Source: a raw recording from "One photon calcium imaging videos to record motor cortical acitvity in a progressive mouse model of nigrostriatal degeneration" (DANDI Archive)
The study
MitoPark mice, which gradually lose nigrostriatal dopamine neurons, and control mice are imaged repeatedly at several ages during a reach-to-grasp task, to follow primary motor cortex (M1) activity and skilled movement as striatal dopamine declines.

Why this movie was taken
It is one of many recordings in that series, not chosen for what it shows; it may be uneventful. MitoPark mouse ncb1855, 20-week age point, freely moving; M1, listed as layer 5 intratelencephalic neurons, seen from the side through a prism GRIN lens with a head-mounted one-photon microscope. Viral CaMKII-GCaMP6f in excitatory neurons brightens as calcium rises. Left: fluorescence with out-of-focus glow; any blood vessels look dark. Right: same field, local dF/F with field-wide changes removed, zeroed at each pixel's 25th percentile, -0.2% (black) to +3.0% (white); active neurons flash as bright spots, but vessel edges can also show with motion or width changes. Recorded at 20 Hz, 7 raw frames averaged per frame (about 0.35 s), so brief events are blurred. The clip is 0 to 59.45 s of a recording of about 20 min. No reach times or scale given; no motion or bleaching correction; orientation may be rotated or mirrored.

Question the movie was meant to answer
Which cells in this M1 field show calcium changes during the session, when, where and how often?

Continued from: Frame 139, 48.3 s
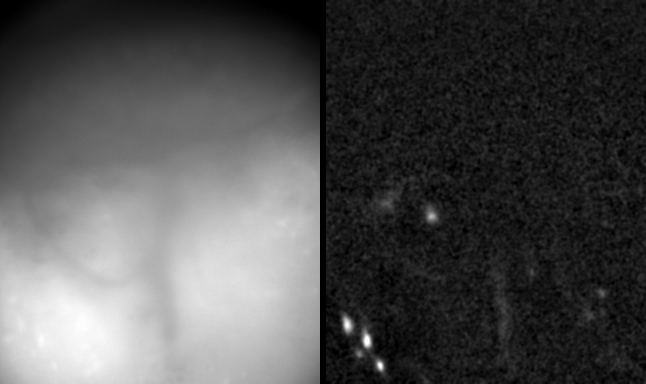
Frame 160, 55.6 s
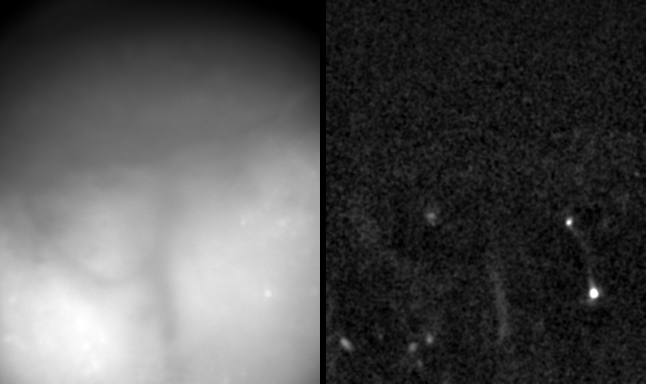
Across the large vessel, two bright spots joined by a thin process become active together twice, which suggests they may belong to one neuron. Both peak at 51.8 s, fall to faint points by about 54 s, rise again from 54.6 s and are strong by 55.6 s, with the process visible both times. The brighter spot, clear in raw fluorescence, is probably the soma, and the other a dendritic segment in focus; two connected or co-driven cells remain possible. One neighbouring cell flashes earlier, at 50.7 s, and fades as the linked pair lights up. Another nearer the side edge is lit at 49.3 to 49.7 s and fires a strong burst at 51.4 s.

On the curved branch's side, the synchronous trio separates: the two outer cells drop by 49.7 s while the middle one stays strong, then declines by 51.8 s. A separate neuron beside them rises from 52.5 s, is brightest near 54.2 s and is dimming by 55.6 s. A field-edge cell is active from 49.3 to 52.5 s.

The source within the branch's curve brightens again to a second peak near 50.7 s, then wanes slowly. Displacement is brief, at 48.6 and 52.5 s, so it is an unlikely cause of these changes.

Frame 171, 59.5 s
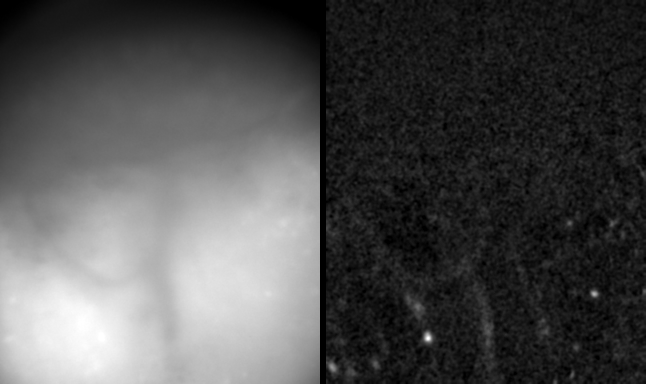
Across the large vessel, the linked pair winds down slowly while a neuron on the curved branch's side fires again. In raw fluorescence both spots peak at 56.0 s and then decline in parallel, each to about half by 58.1 s; the probable soma only looks steady for longer because the local-change display reaches its limit. The thin process, always the faintest part, is lost by 57.0 s. This shared course supports one neuron without excluding two co-driven cells; the slow fall suggests tapering firing instead of decay after one burst. Between them and the vessel, one source appears at 56.3 s, a neighbour joins at 57.0 s, and both are gone by 58.1 s. Another cell across the vessel, nearer the field edge, flashes at 58.4 s.

On the branch's side, one of the cells lit at 55.6 s nearly vanishes by 58.1 s, then reappears in the same place and is strong by 59.5 s, fitting a renewed burst. The elongated patch beside it could be a dendrite, another cell or the vessel edge.

The source within the branch's curve peaks near 56.7 s and is lost by 58.8 s, consistent with calcium clearance. The stronger vessel streak and edge mottling at 57.0 to 57.4 s suggest brief displacement, so small changes then are less certain.

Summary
This M1 field works by sparse, shifting activity: a few excitatory neurons fire at a time while most stay near baseline. Spikes admit calcium, GCaMP6f brightens, and the signal fades as calcium is cleared. The field starts mostly quiet (0.0 s). On the curved branch's side, activity passes through a local cluster from 5.2 to 8.0 s, then lulls near 11.5 s and around 22.7 s. Across the large vessel, a side-edge neuron fires strongly from 30.1 s, peaks near 31.5 s and fades slowly, faint by about 36.7 s. Neighbouring cells on the branch's side join in at 37 to 39.5 s (38.1 s shows several), and one is active from 40.6 to 44.8 s with a dip at 42.3 s. Three neighbours rise almost together at 46.2 s, then separate by 49.7 s. A linked pair across the vessel is active at 51.8 and 55.6 s. At 59.5 s one clear cell remains on each side. Repeated tissue displacement, as at 10.8 s, interrupts the record and accounts for most of the streak along the vessel. Neither dopamine loss nor reaching can be read from this clip.

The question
The movie answers this partly. A threshold search finds about 66 compact active sources, 37 on the curved branch's side and 29 across the large vessel, all in the bright labelled tissue. About half rise more than once; one near the branch-side field edge peaks five times (15.0, 24.8, 30.1, 35.0 and 37.1 s). The largest event of a source typically lasts 1.2 s at half height, and nine last 2.8 s or more. These counts depend on the threshold, averaging blurs bursts, neighbours overlap, and displacement mimics edge cells, so they are not firing rates. Silence in the dim region may reflect weak expression or light; a clip from this mouse at 14 weeks is silent there too, although its field may not match exactly. Cell type is taken from the listing, and links to reaching cannot be tested without reach times.

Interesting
1. Some neurons stay active for about four seconds (41 to 45 s), too long for one GCaMP6f decay. This could mean sustained firing during a posture or movement, or slow calcium clearance. I am fairly sure it outlasts a single burst, but not why. A clip from a control mouse of the same age holds similarly long events, so they need not reflect dopamine loss. Faster motion-corrected traces aligned to behaviour, or electrophysiology, would test it.

2. Close neighbours on the branch's side are recruited in sequence (5.2 to 8.0 s) or almost together (46.2 s). Shared input or local excitation could produce this; chance and scattered light could contribute. Confidence is moderate to low. Compare correlation against distance over the full 20 minutes, using demixed traces and shuffled controls, across ages and in control mice.

3. Two spots joined by a thin process rise and decline in parallel, twice (51 to 59 s), perhaps a soma with its dendrite. Their time courses match closely (correlation 0.97). I am moderately sure that they are one neuron. Repeated co-activity at full frame rate, or two-photon imaging with sparse labelling, would test it.

